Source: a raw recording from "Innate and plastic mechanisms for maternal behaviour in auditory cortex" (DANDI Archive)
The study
Mouse pups away from the nest emit ultrasonic distress calls, and virgin females can learn to retrieve them while co-housed with a mother and litter. The authors imaged calcium in excitatory or inhibitory auditory cortex neurons of female mice during tones, pup calls and tempo-morphed calls, asking how much call sensitivity is innate and how experience and oxytocin shape it.

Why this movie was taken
It is one of many recordings collected to compare responses across sounds and animals, and was not chosen for what it shows. It shows the right auditory cortex of a living, pup-experienced (co-housed) C57BL/6 virgin female by two-photon imaging. A calcium indicator (not named) in excitatory neurons brightens as calcium rises with firing. Pup calls with changed intervals between syllables were played; sound times are not stored. The session name includes 71b, listed as a prototypical call, and a series of numbers that is not explained. One grey panel, 0 to 58.62 s, 230 frames about 0.26 s apart, from raw frames 1503-1736 of 2020. A 5-frame (1.3 s) running mean and 1.1 px smoothing blur brief events; fine flicker is photon noise. Contrast is fixed. Motion and bleaching are uncorrected, the scale is unknown, and the view may be rotated or mirrored.

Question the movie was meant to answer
Do excitatory neurons in an experienced female's auditory cortex change calcium while tempo-morphed calls play, and if so which cells and when?

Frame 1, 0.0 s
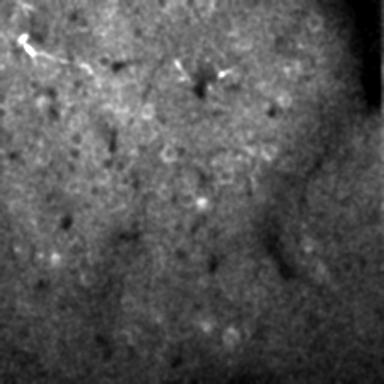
Excitatory neurons of the right auditory cortex sit here in a dense felt of dendrites and axons, probably in the upper layers. Several cell bodies appear as pale rings around darker centres, as expected when the indicator fills the cytoplasm but is kept out of the nucleus. The diffuse glow between them is neuropil, pooled signal from many fine processes. Dark spots and short streaks are probably capillaries and unlabelled cells, and the broad dark bands and corner are probably shadows of larger overlying vessels.

When sound drives these neurons through thalamic and local inputs, spikes open voltage-gated calcium channels. Calcium then enters within milliseconds, and the indicator brightens and fades more slowly. The experiment asks whether altering the gaps between syllables changes which cells fire in a female that has lived with pups.

At this moment most somata barely exceed the neuropil, which fits sparse or low firing, though one frame cannot separate resting brightness from activity. A few compact, filled bodies are brighter; they could be active, strongly expressing or unhealthy cells. The intensely bright branched process and the two short ones flanking a dark gap could be heavily labelled dendrites or autofluorescent perivascular cells. Only changes over time will tell.

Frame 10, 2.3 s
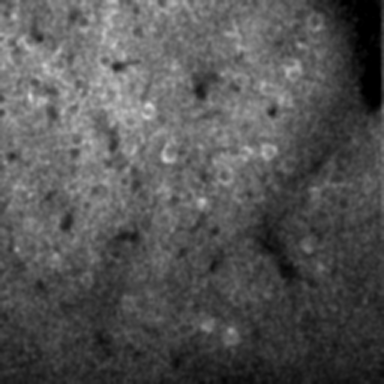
Several thin processes finish a calcium event and return to rest, which points to dendrites or axons that were active when the clip began. The intensely bright branched process and the two short ones flanking the dark gap peak together at about 0.5 to 0.8 s, then fade to a faint trace by about 2 s; the thin inward arm of the branched process is gone soonest, by about 1 s. The ring somata and dark vessel-like profiles around them keep their place, shape and contrast, so the tissue has not visibly left the imaging plane. Spikes or local dendritic events probably admitted the calcium, and pumps and buffers then removed it. The running mean blurs each time by about a second.

The central compact cell and the small bright soma lower in the tissue dim more slowly over the same two seconds, as expected if both were clearing calcium from firing before the start. Another thin process, beyond the oblique dark band, starts to brighten at about 2 s. The ring somata stay near resting brightness. Nothing here can be called a response to sound, because sound times are missing.

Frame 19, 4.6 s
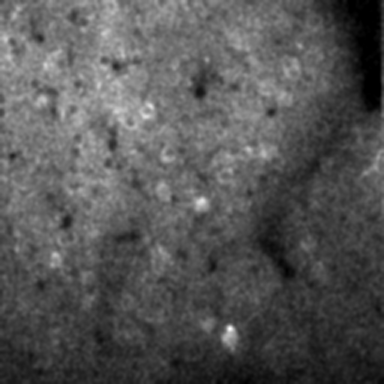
Several separated neurons begin to load with calcium within about a second, a small population event. The lowest bright cell leads: it is a faint ring until about 3.3 s, then roughly doubles above the neuropil by 4.6 s, most strongly at one small spot on its edge. The central compact cell rises from about 3.6 s and the lower soma follows from just after 4 s. A branched process emerges at the tissue edge beyond the oblique band over the same period, and a faint soma below the lower one brightens too. The diffuse neuropil also rises by one to two percent, which fits more input or firing across many unseen processes.

The ring cells beside the band and the dark, probably vascular profiles hold steady, so spikes admitting calcium explain these selective rises better than refocusing. The pale soma near the central cell brightens only slightly, too little to judge. The thin process beyond the band has meanwhile faded, after a brief event.

Shared input could align the cells, whether sound or spontaneous network activity; without sound times neither can be chosen.

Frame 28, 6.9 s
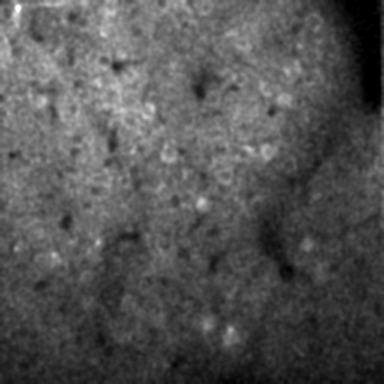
The small population event ends and its members clear calcium. The lowest bright cell peaks near 4.6 s and has lost more than half of its rise by 6.7 s, while its close neighbour stays near resting brightness. The central compact cell peaks at about 5 s and the lower soma a little later, at about 5.4 s, then both fall; a soma below the lower one follows the same course. The branched process at the tissue edge fades to about half its peak by 6.7 s. A fast rise and slower fall in each, with no common time of peak, suits spikes followed by pumping and buffering.

The tissue wobbles sideways at about 5.5 s, by roughly a tenth of a soma width, and returns within a second. Ring cells and vessel-like profiles look the same before and after, so this does not account for the fading.

New calcium appears elsewhere: a process at the upper margin away from the dark corner becomes very bright by 6.7 s, and a small spot near the lower soma brightens with it. Activity is passing between different cells and processes, but it cannot be tied to a call.

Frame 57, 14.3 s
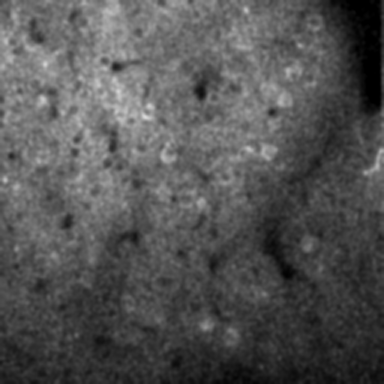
One excitatory neuron gives a clear single-cell calcium rise. In the neuropil on the side opposite the dark corner, a soma is barely visible until about 10.5 s, climbs to a faint ring by 11 s, then jumps at 12.3 s to a peak at 13.1 s and falls back by 14.3 s. Its nucleus stays dark, as expected for a cytoplasmic indicator. A few spikes followed by a stronger burst would probably give this two-step rise, with calcium then pumped out or buffered; the running mean hides the true onset and decay. Most neighbouring somata do not join in, which fits sparse firing, but without sound times it could equally be spontaneous.

The bright stretch of the branched process seen at 0 s flashes again at 13.1 s, and the branched process at the opposite tissue edge brightens from about 14 s. Each appears in place while the tissue around it holds still, so repeated calcium events in dendrites or axons are the likelier reading. The very bright process at the upper margin peaks near 7.5 s and is fading by 8.7 s. The lowest bright cell returns to resting brightness by about 10 s, so its ring is simply the quiet cell.

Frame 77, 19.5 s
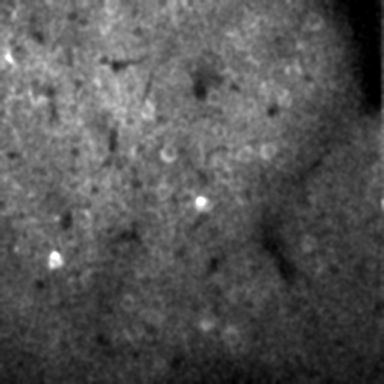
Two excitatory neurons now fire strongly at nearly the same time, the largest calcium rise so far. Between 18.7 and 19.5 s the central compact cell and the lower soma, on the side away from the dark corner, go from barely above neuropil to intensely bright. Nearby ring cells and vessel profiles do not change, so bursts of spikes admitting calcium are the best explanation. Two other sites rise in the same second: a body at the tissue margin above the lower soma and a spot at the opposite edge. The neuropil brightens slightly as well. Shared input, perhaps sound, could recruit all four, and the central cell and lower soma also rose together, more weakly, near 5 s; the running mean still blurs their exact order.

Before this, several short segments of thin process around the large central dark profile brighten together at about 17 to 17.7 s and are gone by 18.7 s. Calcium in dendrites or axons would do this. The branched edge process peaks near 15 s and fades over about two seconds, and a small spot at the upper margin stays bright from about 14.5 to 16.5 s.

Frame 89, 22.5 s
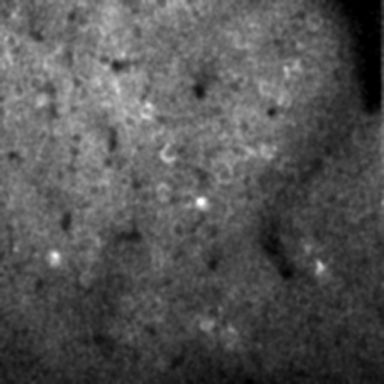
The two strongly active neurons finish their bursts and begin clearing calcium. The central compact cell and the lower soma are brightest around 20.0 to 20.7 s and, by about 22.5 s, both have lost roughly half of their rise, more slowly than they gained it. Calcium probably enters quickly with spikes, then pumps and buffers remove it while the indicator releases it slowly. The bright centres of both cells reach the display limit near the peak, so their true heights are hidden. The marginal body and the edge spot that rose with them peak at about 20 to 20.5 s and return nearly to rest by 22.5 s, as shorter bursts or thinner processes would.

The short process on one side of the large central dark profile, bright at the start of the movie, brightens again to a peak near 21 s and is gone by 22.3 s, probably another dendritic or axonal calcium event. From 22.0 s a small angular body beyond the oblique dark band also loads with calcium. The vessels and quiet ring cells hold still, so the plane has not visibly moved. Most neighbours stay near baseline, and no sound time ties this to a call.

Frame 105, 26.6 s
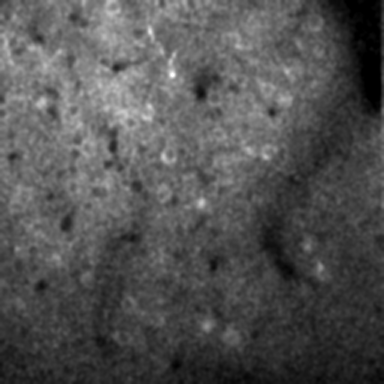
The two neurons that burst near 19.5 s finish recovering. The lower soma falls to near neuropil by 23.6 s, makes a slight second rise around 25 s, and settles by 26.6 s, while the central compact cell declines more evenly and is still visible at 26.6 s. Pumps and buffers probably restore resting calcium, with different burst lengths or clearance rates explaining the mismatch; the small second rise would be a few more spikes in one cell only.

The angular body beyond the oblique dark band peaks at about 23.6 s and dims to less than a third of its rise by 25.6 s. Its fast rise and slower fall in still tissue look like calcium in a small soma or a thick dendrite. A process beside the large central dark profile flashes a second time near 24.7 s.

A thin forked process beside the same dark profile is faint at 25.9 s and bright at 26.6 s, its branches and swollen end brightening together. These are the same segments that flashed at about 17.4 s, so this is probably one dendrite or axon with a repeated calcium event, from a local spike or back-propagating action potentials. Most somata remain quiet, and call timing is unknown.

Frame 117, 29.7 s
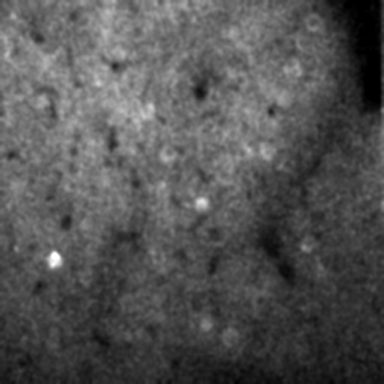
The same two excitatory neurons load with calcium together again. The lower soma on the side away from the dark corner is barely above neuropil until 28.7 s, then becomes intensely bright by 29.4 s and stays so at 29.7 s. The central compact cell, weakest around 28 s, climbs from 28.7 s to only about a third of its rise near 20 s. Renewed spike bursts would do this, strong in the lower cell and probably shorter in the central one. The tissue holds its plane, so the unequal sizes belong to the cells. The edge spot that joined the earlier burst rises only faintly, and the marginal body does not join.

A joint rise about 10 s after the last one, and after a weaker one near 5 s, makes chance coincidence less likely and shared input more plausible. That input could be sound or spontaneous network activity; without call times, repetition alone cannot decide. Most neighbours remain quiet.

The forked process loses about half its brightness by 27.9 s and is faint by 28.7 s, a rise and fall that fits a brief calcium event in one dendrite or axon.

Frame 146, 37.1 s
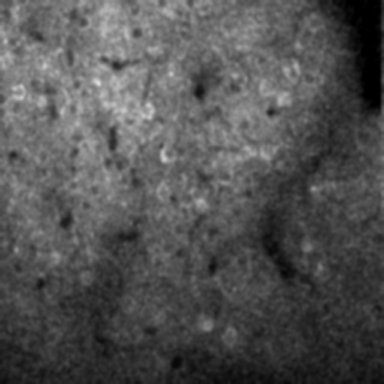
The two co-active neurons finish their second strong burst in two steps. The lower soma peaks at about 29.9 s, falls partly by 31 s and holds a shoulder to about 32 s, while the central compact cell dips at 30.7 s and rises again at 31.2 to 31.7 s. A second, smaller round of spikes in both cells probably caused this. Afterwards the lower soma drops close to rest by 34 s, and the central cell, though less strongly driven, takes until about 36 s. The lower cell again recovers first, so its spiking probably stops sooner or its calcium clears faster.

Activity elsewhere is brief and scattered. The forked process beside the large dark profile brightens again at about 31.2 s, and a short curved process below the oblique band is bright near 32 s. A small spot near the lower soma lights at 33.8 s, a process at the upper margin at about 35 s, and a thin one beyond the band at about 36.9 s. A ring cell at the far tissue edge begins to brighten just before 37.1 s. Vessels and quiet rings keep their form throughout, so these are probably separate calcium events in dendrites, axons and one soma.

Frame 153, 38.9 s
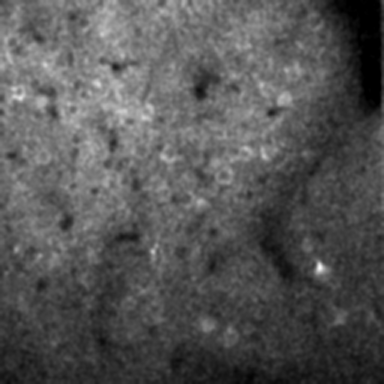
Activity shifts to a different set of cells and processes while the co-active pair rests. The ring cell at the far tissue edge brightens by 37.4 s, dips slightly, and rises again by 38.9 s, so it probably fires in two short bouts. A thin process along the tissue margin near the dark corner, short segments beside the oblique band and another beside the large central dark profile all brighten between about 37.4 and 38.4 s, then fade. Their shared timing would suit one neuron's dendrites or axon, or several processes driven together; the view cannot show whether they connect.

The small angular body beyond the oblique band, faint until about 38.4 s, becomes intensely bright by 38.9 s, as it did near 23.6 s, and a fainter body farther beyond the band rises with it. Spikes admitting calcium are the likely cause, because quiet ring cells and vessel-like profiles do not change.

The central compact cell stays only modestly above neuropil and the lower soma stays at rest, so this event does not recruit the pair. Whether a call preceded it is unknown.

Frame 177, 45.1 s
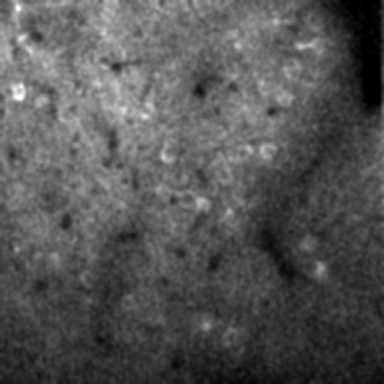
A broader set of excitatory neurons fires in sequence, mostly without the co-active pair. At about 39.7 s the angular body, its fainter companion beyond the oblique band and the ring cell at the far tissue edge peak together, with short processes in the lower tissue. A soma below the lower one, also active near 5 s, peaks at 40.4 s and the thin process beyond the band at 40.7 s. The soma that fired at 13.1 s follows at about 41 s and fades by 44 s. The neuropil brightens too, so many unseen processes probably take part.

The far-edge ring cell clears most of its calcium by 42 to 43 s, then becomes intense at 45.1 s, while its neighbour rests. Separate bursts under different inputs explain their opposite courses. A process near the dark corner peaks at about 44.5 s, and others at the opposite upper margin are bright by 45.1 s.

The lower soma makes two small rises alone, near 40 and 43 s, while the central compact cell stays flat. The pair can therefore fire apart. The central cell rises slightly by 45.1 s. Vessels and quiet rings hold their form, apart from a sideways wobble near 40 s.

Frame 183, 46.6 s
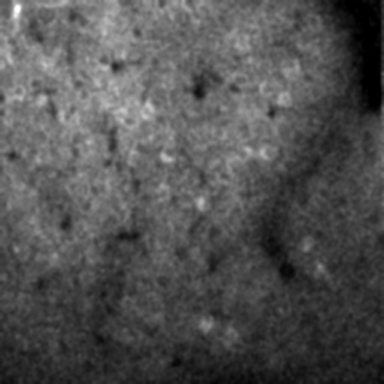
The ring cell at the far tissue edge finishes a burst and clears its calcium quickly. Intense at 45.1 s, it loses about half its rise in a second and is a dim ring around a dark nucleus by 46.6 s, while its neighbour stays pale. The tissue stays in plane, with quiet rings and dark profiles unchanged, so falling calcium is the main cause. This is faster than the pair's recovery after 20 s and resembles the fall of the neighbouring soma after 13.1 and 41 s; a shorter spike train would leave less calcium to pump out. The running mean may still soften the true drop.

The process near the dark corner also fades, ending an event that peaked at 44.5 s. One process at the upper margin on the other side dims at 45.6 s, then brightens again to intense by 46.6 s, as a second calcium event would.

The central compact cell makes a small rise, highest near 45.6 s, and falls back by 46.6 s while the lower soma stays at rest. That is probably a few spikes in one member of the pair, and no third strong joint burst.

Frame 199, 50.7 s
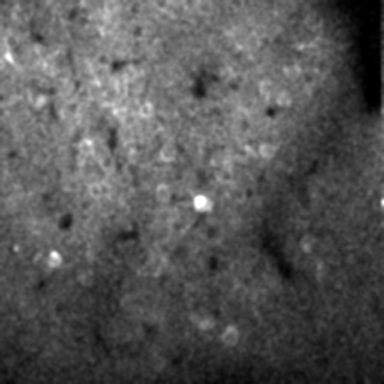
The same two excitatory neurons fire strongly together a third time, after several quiet seconds. The central compact cell is weak at 47.6 to 49 s, rises modestly by 50.2 s, then becomes intensely bright by 50.7 s. The lower soma rises with it from near neuropil. Quiet rings and dark vessel-like profiles stay the same, so calcium entry during spike bursts explains the jump.

This strengthens the case for shared input. The three strong joint rises begin near 19, 29 and 50 s, and a weaker one came near 5 s, so the intervals are irregular. An input that often recurs but sometimes fails to drive the pair would fit, but so few events cannot establish a rhythm or tie it to calls.

The body at the nearby tissue margin and the spot at the opposite edge, which also rose with the pair near 19.5 s, brighten again by 50.7 s. A ring soma above the lower cell starts to rise with them, so activity may be broader this time. The process at the upper margin peaks at about 47 s and fades by 49 s. The blurring at 48.6 to 49.4 s comes from a small sideways wobble.

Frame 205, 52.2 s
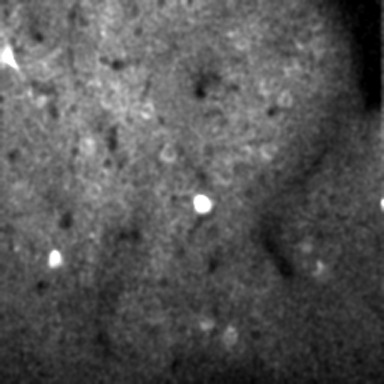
The third strong joint burst deepens and draws in more of the local circuit. The central compact cell and lower soma stay intensely bright from 51.2 to 52.2 s, so spiking probably continues or calcium has not yet cleared; their clipped brightness hides any peak. The marginal body brightens into a triangular shape with a tapering extension, probably a pyramidal soma and dendrite, and stays intense, as does the spot at the opposite edge.

Two ring neurons between the pair and above the lower soma, quiet until now, brighten together to a peak at about 51.5 s. They lose a third to a half of their rise by 52.2 s while the cells around them hold still, so a short burst and clearance explain them. A process near the dark corner, active near 44.5 s, and a small spot below the branched vessel also peak at about 51 to 51.5 s. The neuropil shows its largest rise so far, about four percent within two seconds. This broad, brief recruitment on top of the sustained bursts would suit a sound or a spontaneous network event.

The angular body beyond the oblique band begins to brighten from about 52 s, later than the rest.

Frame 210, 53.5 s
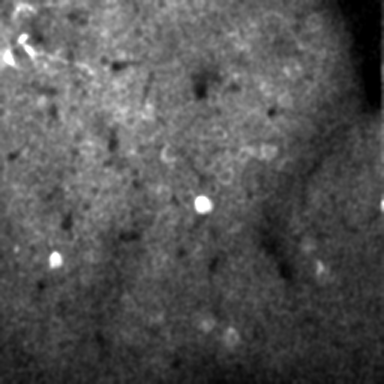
The third joint burst holds: the central compact cell stays intensely bright through 53.5 s and the lower soma barely declines. Continued spiking or slow clearance could sustain them. For the central cell this is already a longer plateau than in its earlier bursts, although clipped brightness hides smaller rises and falls. The triangular body also stays bright, while the edge spot begins to fall and the two ring neurons recruited earlier are almost back to rest, so the burst is outlasting its briefer partners.

A new calcium event starts beside the triangular body. Two short bright segments, a thin process running inward and an arched structure light up together from about 53.0 s. They are the same branched process that was bright at 0 s and partly at 13.1 s. The processes flanking the large dark profile, bright with it at 0 s, stay dark this time, so a return to the starting depth is unlikely; the branched process is probably a dendrite or axon repeating its own event. Quiet rings and vessels do not change.

The angular body beyond the oblique band peaks near 53.0 s, and the lowest bright cell rises briefly and weakly with it.

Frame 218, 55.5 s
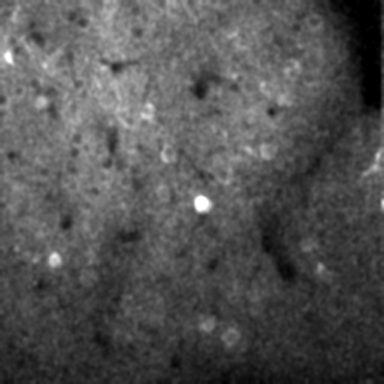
The two co-active neurons part as the third burst ends. The lower soma falls steadily from about 53.5 s and has lost roughly two fifths of its rise by 55.5 s, while the central compact cell stays clipped and shows no visible recovery. The lower cell also recovered first after the bursts near 20 and 30 s, so its spiking probably stops sooner or its pumps and buffers clear calcium faster. The triangular body declines only a little, and the edge spot stays well above rest, so these partners also recover slowly after this longer burst.

The branched process beside the triangular body completes its event: it peaks at about 54.0 s, its thin inward arm fades first, and only a trace of the two bright segments is left by 55.5 s. The other branched process, at the tissue edge beyond the oblique band, rises from about 55.0 s to a peak at 55.5 s, as it did near 5 and 15 s. One fading while the other appears might suggest a moving plane, but quiet ring cells and vessel-like profiles match before and after. Separate dendritic or axonal calcium events are the better reading.

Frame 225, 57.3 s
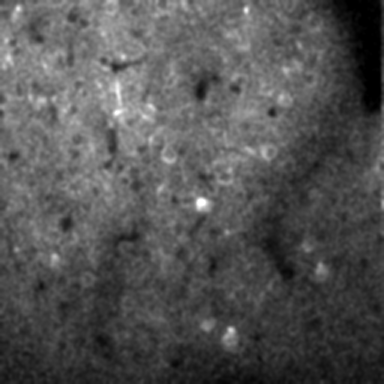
The third joint burst ends in both neurons and their partners. The lower soma keeps falling and is only slightly above rest by 57.3 s. The central compact cell begins to dim only from about 56 s and has lost roughly a third of its visible rise by 57.3 s, with its peak hidden by clipping. The triangular body and the edge spot decline over the same period. Clearance after spiking stops would give this order, which matches the earlier bursts. The quiet rings and vessel-like profiles stay in place, so these falls are not made by movement.

Two new calcium rises begin as the pair recovers. A thin, straight process with a swollen, branching end lights up below the branched vessel from about 56.6 s, probably a dendrite; its swollen end had flashed near 51 s. The lowest bright cell rises again from 56.6 s, most strongly at the same small spot on its edge as near 4.6 s, which looks like a cap. A spot at the upper margin, bright earlier around 15 s, also returns by 57 s. The branched process at the tissue edge fades from its peak.

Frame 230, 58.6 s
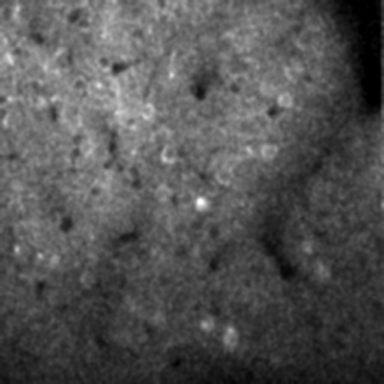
The central compact cell ends the movie still clearing calcium: it dims further but stays well above neuropil, while the lower soma is back near rest, a faint spot. This again fits slower recovery in the central cell, within a small co-active group among mostly quiet excitatory neurons.

The other late events also run their course. The straight process with a swollen end peaks at about 57.6 to 57.9 s and fades nearly to neuropil by 58.6 s. The lowest bright cell peaks at 57.6 s and starts to fall, and the spot at the upper margin and the angular body beyond the oblique band dim. The thin process beside the large dark profile, seen forked at 17.4, 26.6 and 31.2 s, brightens once more by 58.6 s. Each changes alone while quiet ring cells and vessels hold still, as brief calcium events in separate cells, dendrites or axons would.

Strong joint bursts near 19, 29 and 50 s, with a weaker one near 5 s, suggest shared input to the pair, but without sound times the movie cannot attribute them to calls.

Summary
Excitatory auditory cortex neurons admit calcium when they spike, then clear it more slowly with pumps and buffers. Most somata here stayed near the neuropil glow, consistent with sparse firing. Two separated neurons, the central compact cell and the lower soma, brightened strongly together three times: around 18.7–20.5 s, from 28.7 s (the central cell only about a third as much as before), and from about 50 s. A weaker joint rise came at 4–5.5 s. The last event was longest: the central cell stayed clipped to about 56 s, and two otherwise quiet ring neurons near the pair fired briefly at 51.5 s. After each strong event the lower soma returned to near neuropil first.

Other somata had their own transients, at 13.1 and 41 s in one cell, 37–40 and 45 s in its neighbour, and 4.6 and 57.6 s in the lowest bright cell. Thin processes, probably dendrites or axons, flashed for one to two seconds, many repeatedly in the same place. The tissue wobbled sideways by at most about a tenth of a soma width, and quiet rings and vessels kept their form. Dozens of local brightenings had no equally strong local dimmings to match, so calcium, not refocusing, explains most of the change. Very small depth movements cannot be excluded.

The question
Partly. Some excitatory neurons in this experienced female changed calcium during the recording. The central compact cell and lower soma show it best: both rise strongly at 19.5 s, are close to neuropil at 37.1 s, and are intensely bright at 52.2 s, while most neighbours change little. The single-cell transients at 13.1, 41 and 45 s are also secure as calcium rises, and a broader group of cells and processes fired around 39–41 s without the central cell.

Whether the calls caused any of this is not answered. Sound times are missing, there is no silent comparison, and the unexplained numbers in the session name do not supply timing. The movie cannot show tempo preference or an effect of pup experience.

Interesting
1. The central cell and lower soma followed each other closely over the minute (correlation 0.82, above any value found when one trace was shifted by 5 s or more). Yet the lower soma rose slightly alone near 40 and 43 s. They may share an input or belong to one ensemble, driven by sound, arousal or spontaneous activity. I am confident of the co-activity, but not of its cause; the intervals are irregular. Pairwise correlations over the full recording, with silent periods, sound times and pupil or running records, would test it.

2. The lower soma recovers before the central cell after each strong burst. Shorter spike trains, faster calcium clearance or different indicator levels could explain this. The order is fairly secure; the rates are not, because of clipping and the running mean. Targeted cell-attached recording during imaging would separate these causes.

3. The triangular body at the tissue margin and the spot at the opposite edge rise with the pair at both 19.5 and 50.7 s, and track the central cell closely (correlations 0.85 and 0.89). They are probably further ensemble members, though they barely join near 29 s. A shifted field that shows both cells whole would tell.

4. The neuropil rose and fell by two to four percent, with its largest peaks near 5, 20, 39.5, 44 and 51 s, often when several cells fired. In auditory cortex of awake rats, sounds strongly drive fewer than 5% of neurons at any instant [PMC2214813], so a sparse population could still be sound-driven; recorded sound times would decide.

